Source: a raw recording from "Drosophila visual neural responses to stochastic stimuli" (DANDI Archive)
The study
The authors alter ion channel expression in single cell types of the fruit fly motion-detection circuit and ask how the timing of excitatory and inhibitory inputs relates to the speed tuning of direction-selective T4 (light edges) and T5 (dark edges) cells.

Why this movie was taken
It is one of many recordings, not chosen for what it shows, and may be uneventful. By its label (T4T5_GC6f_Mi1), this female is a genetic control with the Mi1 driver and no manipulation. The optic lobe of the living fly is imaged by two-photon microscopy (930 nm); GCaMP6f in T4 and T5 brightens as calcium rises. Left: fluorescence, fixed contrast. Right: dF/F against each pixel's 25th percentile in this clip, -50.1% (black) to +415.0% (white), so no change is dark grey. It covers 0 to 59.69 s in 195 frames, each averaging 4 raw frames (about 0.31 s, assuming 13 Hz; the series header says 3 Hz). Scale and stimulus times are not stored. Frames seem already motion-corrected: black margins, jumps and bright or dark edges in the change panel may be artefacts. Horizontal stripes or uniform flicker are probably stray stimulus light. Orientation is uncertain.

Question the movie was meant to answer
In a control fly, does T4 and T5 fluorescence change during the visual session, and if so where and when?

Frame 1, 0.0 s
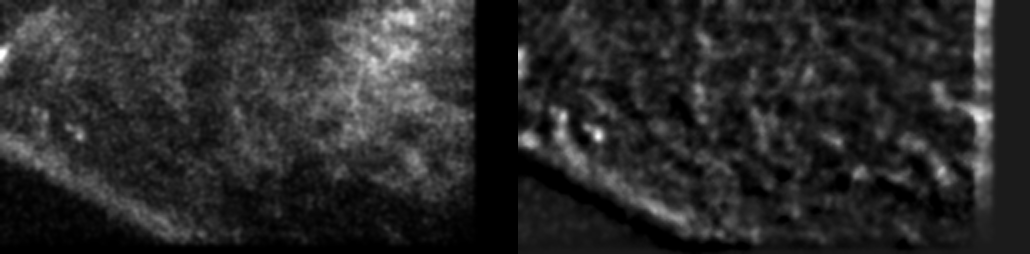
T4 and T5 are the fly's first direction-selective neurons for light and dark edges. In other work, T4 dendrites in the medulla pool excitation from Mi1 and Tm3 with inhibition from cells such as Mi4, C3 and CT1, while T5 dendrites in the lobula draw on Tm cells and CT1. Because these inputs arrive from neighbouring points of the eye with different delays, motion in the preferred direction makes excitation sum before inhibition cuts it off; the delays help set the preferred speed. Both types send axons to four lobula plate layers, one per direction. Mi1 is unmanipulated in this control, so any responses should reflect normal input timing.

For now T4 and T5 appear close to resting calcium. GCaMP6f fills a diffuse neuropil, probably densely packed terminals or dendrites, brightest in one broad zone away from the oblique tissue border, but no layer or patch stands out in the change panel, only fine speckle. Two small puncta near that border lie above baseline and could be active processes. However, the border itself pairs a bright rim with a dark band, as a slightly displaced brain would, so displacement may explain the puncta too.

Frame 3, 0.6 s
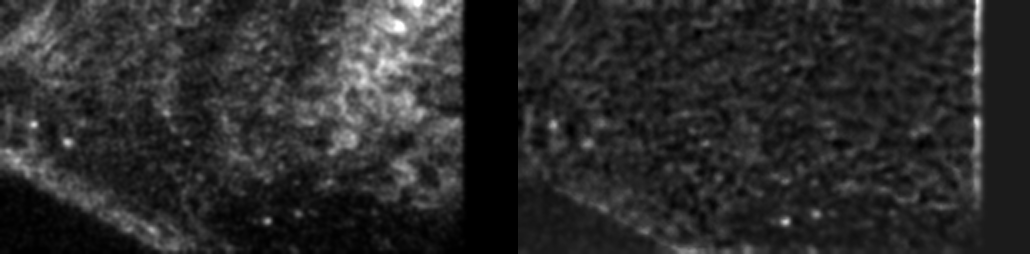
T4 and T5 show no clear calcium response in this interval; the brain seems instead to settle into the imaging plane. The bright and dark pair along the oblique border fades as the tissue shifts, and the neuropil looks sharper, with a lacy texture in the brightest zone, probably labelled processes packed around unlabelled ones. If inputs had driven T4 or T5, GCaMP6f should have risen in a layer or patch of the neuropil, but the change panel becomes more uniform.

The two puncta near the border travel with the tissue and persist, so they are probably real labelled structures, such as neurites cut end-on, and their earlier rise was at least partly displacement. Two more puncta appear by 0.3 s in the dim region beyond the neuropil and remain. Calcium in isolated processes could brighten them, but their arrival as focus changes makes a shift into the plane more likely. This absence does not show unresponsive cells, since stimulus timing is unknown.

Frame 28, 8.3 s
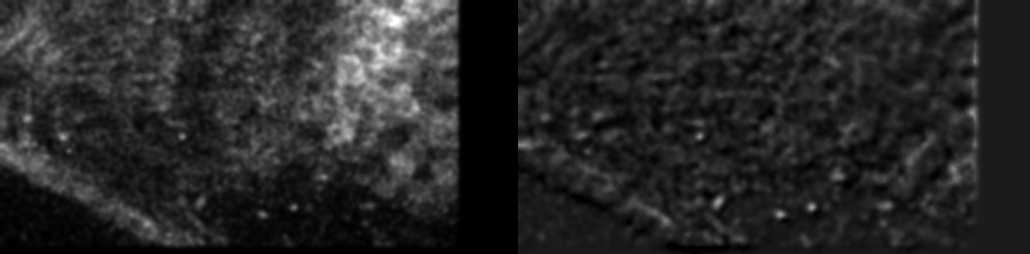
T4 and T5 still show no clear calcium response; over these eight seconds the main change is the brain rocking slightly in the imaging plane. The thin bright rim along the oblique border appears at 3.1 and 7.1 s and gives way to a dark edge by 8.3 s. A slanted streak beside the brightest neuropil, seen at 4.3, 5.8 and 8.3 s, fades when that rim appears, so it probably follows tissue position rather than activity. Muscle contractions or gut movements could cause such shifts.

The two puncta in the dim region stay above baseline throughout. In other work, GCaMP6f signals decay within about a second or less after brief activity, so this persistence favours neurites held in the plane, although sustained calcium in them cannot be excluded. A third, elongated spot, faint at 7.1 s and clearer at 8.3 s, probably entered the same way. The brightest zone keeps its pattern of labelled loops around dark gaps, with no layer brightening as a unit; whether a stimulus was shown is unknown.

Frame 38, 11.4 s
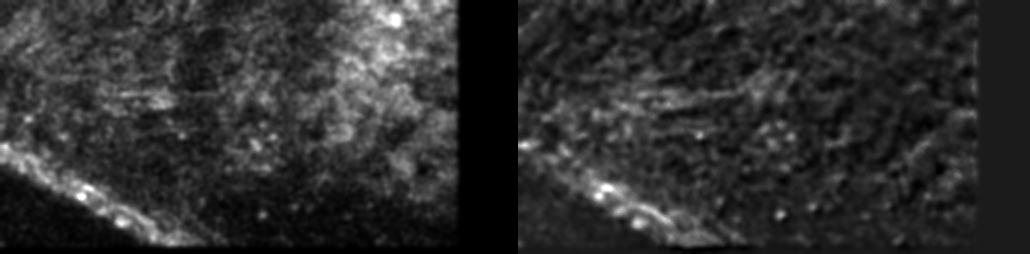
T4 and T5 now give their first convincing calcium response, starting between 9.8 and 10.5 s, just as the stimulus screen probably brightens: stray light beyond the tissue about doubles between 9.5 and 11 s. After a quiet stretch, GCaMP6f rises in a forked, thread-like process beside the oblique band, in two small neuropil patches and in a pair of spots at the neuropil's edge next to the dim region; these strengthen by 10.8 s. By 11.4 s the fork and the pair have largely faded, while beads along the band and elongated processes deeper in the neuropil are bright.

This hand-over between sites, while the brightest zone keeps its pattern, is hard to explain by displacement alone, though 11.4 s shows some shift. Different retinotopic groups are probably being driven in turn by a moving light edge, which in other work excites T4, whereas T5 prefers dark edges (PMC5582866). The oblique border therefore looks like a responsive layer, probably T4 dendrites in the innermost medulla, and the fork may be neurites joining them to axon terminals. T4 and T5 share one label, so this identity is inferred.

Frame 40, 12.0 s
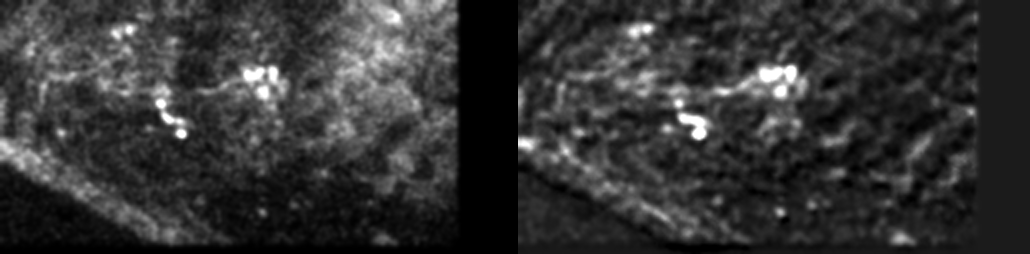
A few T4 or T5 cells now respond strongly, while the oblique band, bright at 11.4 s, falls back. The thread already faintly visible in the neuropil strengthens at 11.7 s, and by 12.0 s the knot of beads at its end and a separate short bead chain reach the top of the dF/F range, at least a fourfold rise. A smaller pair of spots also lights up elsewhere in the neuropil.

A thin process ending in swellings looks like an axon and its terminal boutons, where calcium channels would concentrate the rise. The 0.3 to 0.6 s delay after the band is far too long for conduction along such small neurons, so the terminals probably belong to cells excited later, as a stimulus reached their part of the eye, though slow calcium build-up may contribute. Tissue shift blurs 11.7 s and probably causes the diagonal streaks, but it cannot easily explain such local rises. Whether the two bead groups occupy different lobula plate layers is unclear.

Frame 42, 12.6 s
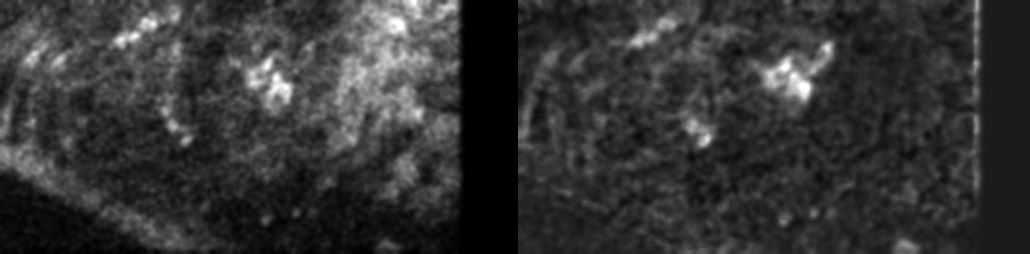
Calcium is now leaving the cells that fired first while their immediate neighbours take over. The thin axon-like process fades by 12.3 s and is lost by 12.6 s, and the short bead chain, still at the top of the dF/F range at 12.3 s, drops sharply by 12.6 s. In the knot, a bead on the side toward the brightest zone, only faint at 12.0 s, lights up at 12.3 s as the first beads weaken; by 12.6 s a spur beyond it has joined. The separate pair of spots similarly extends into a row of beads.

Both groups spread in roughly the same direction, which supports the idea of an edge crossing the eye and recruiting adjacent retinotopic terminals in turn, although neighbouring boutons of one cell could also differ in timing. The falling phase probably combines calcium extrusion and buffering with GCaMP6f unbinding, once excitation ends or inhibition arrives. The beads look softer at 12.6 s, so a focus shift may exaggerate the drop, but it would not readily dim some beads while brightening others.

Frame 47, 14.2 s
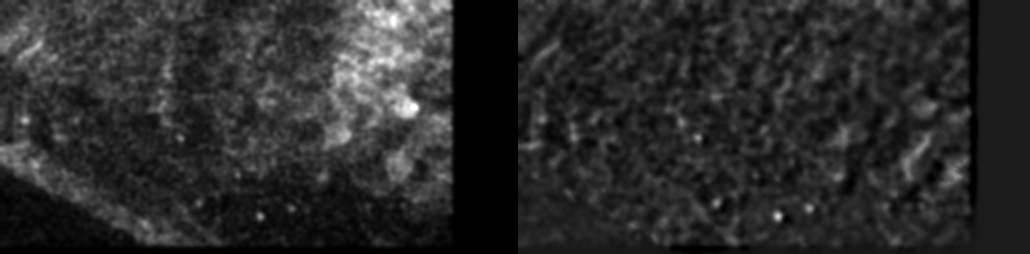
T4 and T5 terminals return close to resting calcium about three seconds after the response began, while two rounded spots in the brightest zone stay active. The beads of the knot and the spot pair dim at 12.9 s, are faint by 13.2 s and are almost gone by 13.5 s; a diffuse patch beyond the knot outlasts most of them. The two spots, at the far margin of the brightest zone, rise to about 60 to 75% above baseline by 13.2-13.5 s. The one nearer the dim region holds that level at 14.2 s as the other fades. They keep rising while the plane looks similar and the beads fall, so displacement is an unlikely cause. Being rounder and slower than the beads, they may be cell bodies or large terminals of cells driven last.

Stray light stays high, so the edge has probably passed and left a bright screen. Focus changes between 12.6 and 12.9 s and may exaggerate the first drop; the further fall is mostly calcium clearance and GCaMP6f unbinding. The dim-region puncta stay bright as the beads fade, which supports their being in-focus neurites. The streaks in the brightest zone at 14.2 s accompany a tissue shift and are probably not activity.

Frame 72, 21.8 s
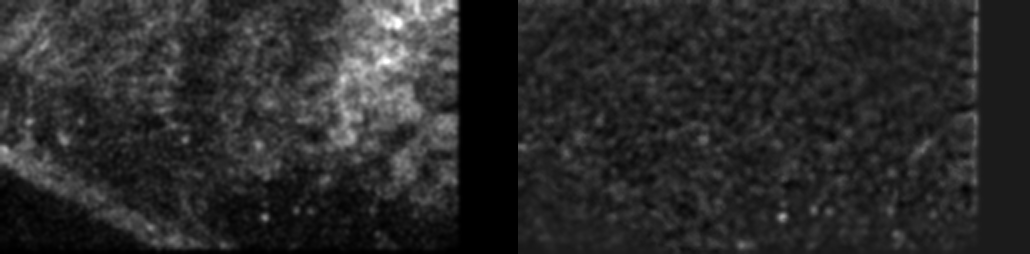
T4 and T5 stay near resting calcium for most of these seven seconds, with no second wave after the first response. Neither the oblique band nor the neuropil where the knot and bead chains fired rises again. Stray stimulus light remains high and nearly steady throughout, so the screen is probably bright with nothing moving across it. That would leave these cells without drive, since they compare neighbouring points in time; in other work, control T4 and T5 cells hardly respond even to full-field flashes (PMC13211874).

The exception is the rounded spot in the brightest zone, which is still about 70% above baseline at 14.5 s, falls to about 30% by 15.4 s and is gone by 16.6 s. The slanted streak near it regains its 14.2 s form at 19.4 s, suggesting a similar tissue position, yet the spot does not return. Its decline is therefore probably calcium slowly clearing from the last structure driven, perhaps a cell body, although its identity is not shown. The broad streaks at 19.7 s come with a marked tissue displacement and vanish in the next frame, so they are not activity. The puncta in the dim region only wax and wane, as before.

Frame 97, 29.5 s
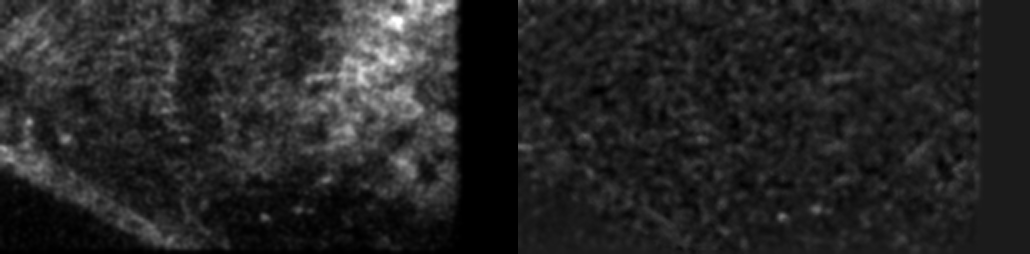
T4 and T5 respond a second time, from about 22.8 s to 25.5 s, now as the stimulus screen probably darkens: stray light beyond the tissue falls by half between 24 and 26 s, the reverse of the first response. At 23.1-23.4 s GCaMP6f rises in beads and slanted processes between the oblique band and the mid neuropil. By 24.3 s a thin, bent process with an elongated swelling is bright there. Deeper in the neuropil one compact bead group peaks at 23.7-24.0 s and a second, farther from the dim region, at 24.3-24.6 s, near the top of the dF/F range.

The oblique band itself stays at baseline, although it brightened strongly in the first response. A dark edge driving T5 would fit, because T5 dendrites lie in the lobula (PMC6338461) and their axons would bypass a band of T4 dendrites, but the label cannot prove cell type. Recruitment again runs away from the dim region, so the edge may have moved the same way. At 25.8 s only a faint spot remains where one bead group was, probably calcium still clearing; it is lost by 27.1 s. The faint short process at the brightest zone's edge at 29.5 s could be weak activity or a focus change.

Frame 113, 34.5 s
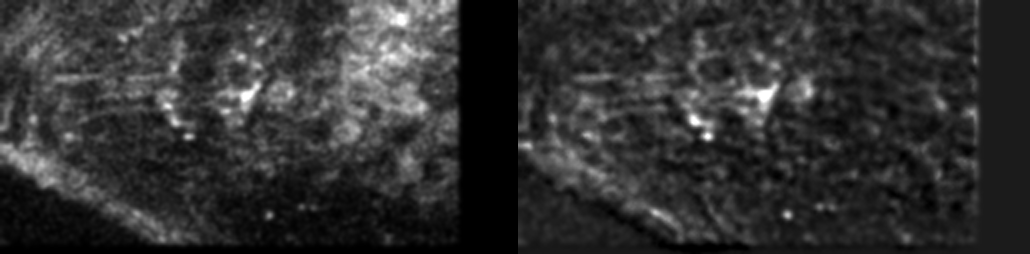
T4 and T5 respond a third time, starting at about 33.8 s after roughly eight quiet seconds, as stray light begins to rise and the screen probably brightens again. A small forked structure deep in the mid neuropil, far from the dim region, brightens first; a branched set of beads nearer that region joins at 34.2 s. By 34.5 s GCaMP6f nears the top of the dF/F range in a compact knot nearer still and in a pair of beads closer to the oblique band, with weaker rises in a rounded patch beyond the knot. This order runs toward the dim region, opposite to the first two responses, as an edge moving the other way would produce.

Onsets near 10, 23 and 34 s go with alternate brightening and darkening of the light, which favours a stimulus over spontaneous activity. Several thin, nearly parallel processes also brighten from the band side toward the beads; they are probably axons of neighbouring columns feeding these terminals. The brightest zone shows no comparable rise. The band's upper part also brightens by more than half even after allowing for the tissue shift, as in the first response but not the second, which fits T4 dendrites driven by a light edge.

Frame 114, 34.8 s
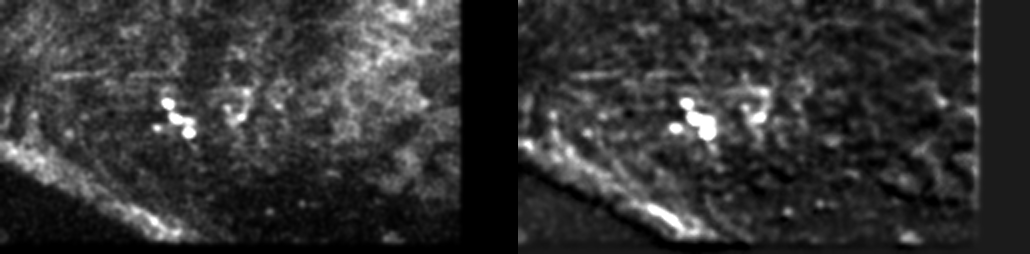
A cluster of T4 or T5 terminals fires strongly as the deeper knot declines. The pair of beads near the oblique band becomes at least four beads within 0.3 s, most at the top of the dF/F range, or more than five times baseline. They include a separate bead on the band side that was barely visible before. Such a fast, focal rise suggests strong excitation opening calcium channels in neighbouring boutons, from one branched axon or several adjacent cells.

The knot meanwhile loses its brightest branch and keeps a smaller active spot nearer the dim region, and the rounded patch beyond it fades. In both groups the active part now lies closer to the dim region than 0.3 s earlier, so two sets of terminals, perhaps in different lobula plate layers, may be following one edge, with the set near the band peaking later.

The band's lower end brightens too. Its dark edge and the altered texture of the brightest zone show a tissue shift, but the rise remains two- to threefold at matched tissue positions, well beyond the fluctuations of quiet stretches. T4 dendrites there are therefore probably active, while the shift may exaggerate the knot's dimming.

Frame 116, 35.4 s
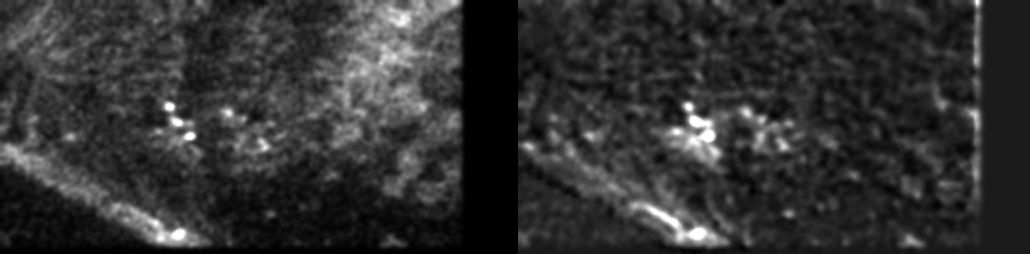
T4 or T5 calcium now spreads from the brightest beads into adjoining neuropil. The bead cluster stays near the top of the dF/F range at 35.1 s and begins to shrink by 35.4 s, while a diffuse patch with small spots appears on its side toward the dim region and persists. This patch could be finer boutons of neighbouring cells recruited next, or slower filling of the same arbors.

The deeper knot changes similarly: its upper branch is lost by 35.1 s, and smaller spots, including one farther out that strengthens by 35.4 s, take over. Both groups keep advancing toward the dim region, as two terminal sets following one moving stimulus would, perhaps in different lobula plate layers.

The band's lower end, with a compact spot at its tip, stays two to three times above baseline at 35.1 and 35.4 s. The tissue is shifted, but at matched positions the rise is still far above that of quiet stretches, so it is probably calcium in T4 dendrites or the first part of their axons. Stray light is reaching its highest level, which fits a light edge finishing its sweep across the screen.

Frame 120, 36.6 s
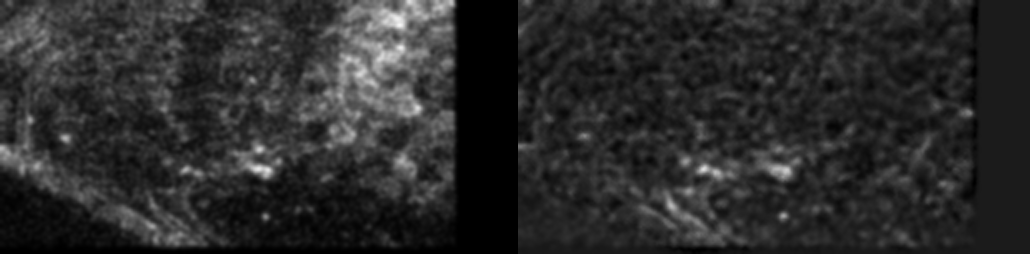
T4 or T5 terminals at the neuropil's edge, next to the dim region, are now recruited as those that fired earlier decline. In the bead cluster, the first beads drop sharply by 35.7 s while spots at its leading edge strengthen; by 36.0 s these form a bright new pair. The knot hands over in the same way to a compact group, so the two sets advance in parallel. This supports one moving stimulus crossing matched retinotopic positions, perhaps in two lobula plate layers.

A thin process running from the band's lower end, bending sharply and reaching the new pair, also lights up at 36.0 s. It is probably the axon feeding these boutons. A separate process makes newly recruited cells likelier than slow filling of the same arbors.

The axon and beads weaken by 36.3 s and more by 36.6 s as calcium clears, although a tissue shift exaggerates the last drop. No further group takes over, perhaps because drive has passed the edge of the labelled terminals in this plane.

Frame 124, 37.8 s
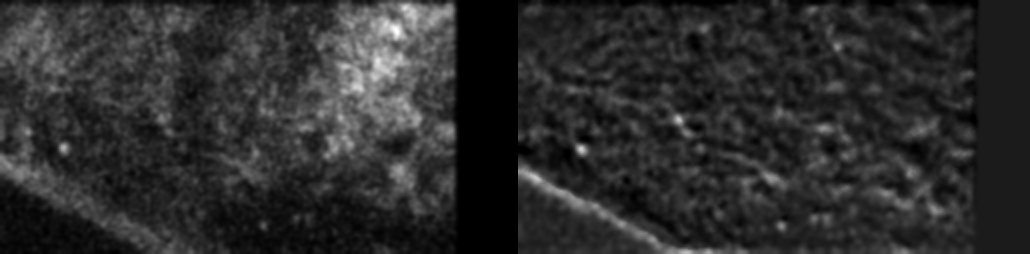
T4 and T5 come back to rest, closing the third response about three seconds after it began, much like the first. The bead cluster near the band is lost by 36.9 s, although the tissue shifts and blurs then, so its drop looks steeper than the calcium fall probably was. The deeper compact group outlasts it, shrinks to a faint hooked remnant at 37.2 s and is gone by 37.5 s. Because the dim-region puncta are sharp at 37.5 s, loss of focus is an unlikely cause; calcium clearance and GCaMP6f unbinding without renewed drive probably are.

At 37.8 s a slender process near the deeper group's former site and two or three spots farther toward the band rise modestly. They could be newly active neurites, but the bright rim along the band and streaks across the whole neuropil appear at the same moment, so displacement is likelier. No new wave is established.

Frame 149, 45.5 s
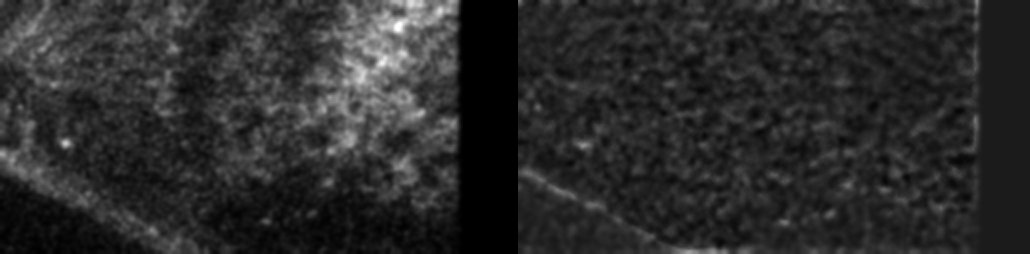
T4 and T5 stay near resting calcium for these eight seconds, with no bead group, axon or layer rising as in the three responses. Stray light stays high and almost steady, as it did after the first response, so the screen is probably bright with nothing moving across it. That leaves cells that compare neighbouring points in time without drive. If the roughly 12 s rhythm holds, a fourth response should begin near 46 s.

The slender process and spots that rose at 37.8 s are gone by 39.1 s, together with most of the border rim. Strong tissue displacements at 39.7 and 40.9 s bring back the rim, the bright punctum beside the band and spots in nearly the same places, with streaks across the whole neuropil; aligning the tissue removes most of these changes. Displacement therefore explains most of what rose at 37.8 s, although a little weak calcium in the slender process cannot be excluded.

The punctum beside the band mostly brightens with the rim, but at 44.3 s it is bright without it. Since its surroundings stay quiet, a small depth change is likelier than activity in that neurite.

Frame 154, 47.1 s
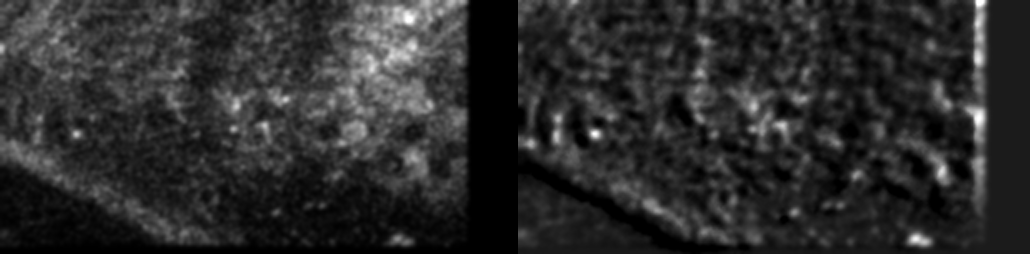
T4 and T5 begin a fourth response between 46.5 and 46.8 s, about when the roughly 12 s rhythm predicted. A small terminal in the mid neuropil, faint at 46.5 s, becomes bright in both fluorescence and dF/F at 46.8 s; by 47.1 s it has weakened while spots nearer the band and the dim region brighten. This local hand-over suggests excitation passing to neighbouring boutons or columns, as in earlier responses, although these rises are smaller so far. The oblique band shows no rise beyond displacement, as in the second response but unlike the first and third, so T5 rather than T4 may be carrying this one.

The tissue also shifts substantially from 46.8 s. The border gains its dark edge and the punctum beside the band acquires dark surroundings, so the curved processes in the brightest zone are more likely displaced structures than active cells. The bright patch at the dim region's far edge is less clear-cut: a patch there also rose during each earlier response, including moments with little shift, so it may be an active process. Depth change may add to the spots.

A thin, hooked process near the band's lower end stands out at 45.8 s only. It could be a briefly active axon, but a momentary focus change would do the same.

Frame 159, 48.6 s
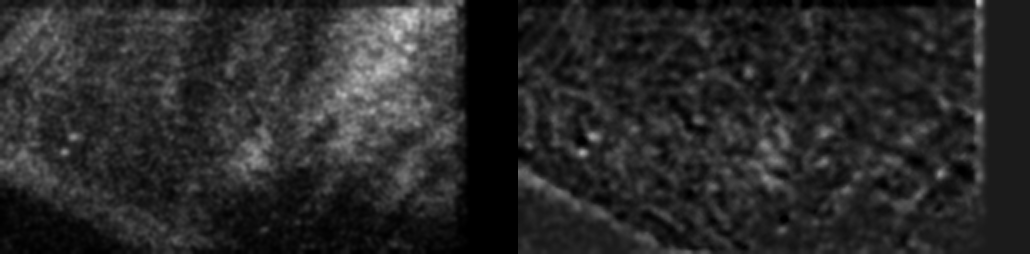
T4 or T5 terminals in the mid neuropil carry the fourth response forward, and this interval makes it more convincing. The patch stays above baseline at 47.4 and 47.7 s, when the border's dark edge has gone and most displacement features fade, so local calcium is the likelier cause. It first holds a few beads, then at 47.7 s a broader haze with short processes, perhaps fine arbors of neighbouring cells.

The activity then moves toward the dim region. The tissue lies similarly at 47.1 and 48.3 s, yet the bead farthest from the dim region is much weaker at 48.3 s while spots on the near side have appeared. By 48.6 s a compact patch remains there, although blur from movement hides individual boutons. This direction matches the third response and fits one moving stimulus recruiting adjacent columns. The rise stays well below the top of the dF/F range and no second group clearly advances in parallel, so fewer or more weakly driven cells are probably in this plane.

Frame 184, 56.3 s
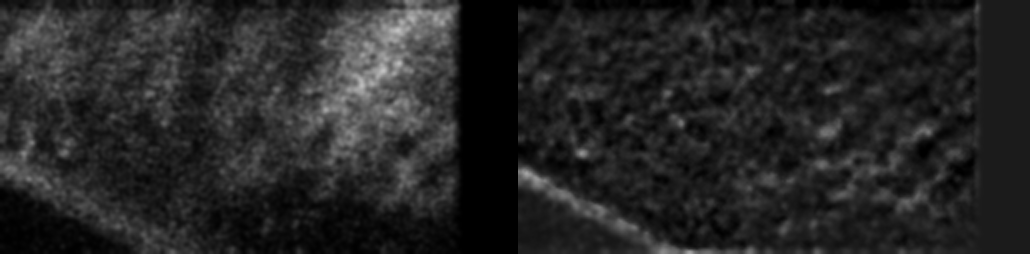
T4 and T5 return to near resting calcium, ending the fourth response between 48.6 and 49.8 s, at most about three seconds after it began, like the first and third. At 49.2 s the mid-neuropil terminals that fired last keep only a faint haze, probably calcium still clearing. Stray light beyond the tissue falls by about half as they fade, reaching its low level by 49.7 s, so the screen has probably been darkened by a dark edge, as in the second response. That fits T5, the dark-edge cell (PMC5582866), and the oblique band, probably T4 dendrites, stayed quiet in this response too. No bead group or axon takes over up to 56.3 s, while the light stays low, so motion drive is probably absent.

The strong rises at 51.1 and around 53 s are probably not activity. The border rim, the punctum beside the band and curved processes around the brightest zone brighten together beside dark edges as the tissue shifts, and weaken when it returns. At 56.3 s the rim returns, with the punctum and a spot at the brightest zone's edge in nearly the same places, as a recurring tissue position would produce. If the roughly 12 s rhythm holds, a fifth response should begin near 58 s.

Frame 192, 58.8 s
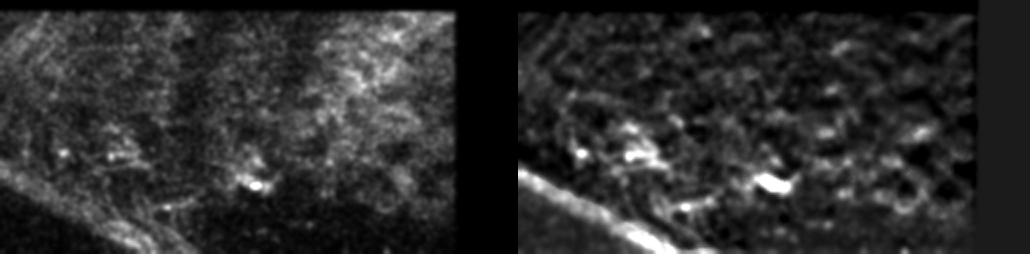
T4 and T5 begin a fifth response between 57.8 and 58.5 s, close to the predicted time. Stray light about doubles between 56.5 and 58.6 s, so the screen is probably brightening again, as in the first and third responses. A haze in the mid neuropil and fibres at the band's lower end brighten first, blurred by a tissue shift. By 58.8 s GCaMP6f fills a branched group of beads there, a compact pair at the neuropil's edge, near the top of the dF/F range, and a thin process with a swelling beside the band.

The tissue lies much as it did at 57.8 s, with the same rim, punctum and loops around dark gaps, yet these structures were then dark. Calcium entry therefore explains them better than displacement. The band's lower end also gains signal, as it did whenever the light rose but not when it fell, which again fits T4 dendrites driven by a light edge.

The edge pair and band-side process recall the first response's onset, so an edge of the same direction may have returned, although cell identity is unproven.

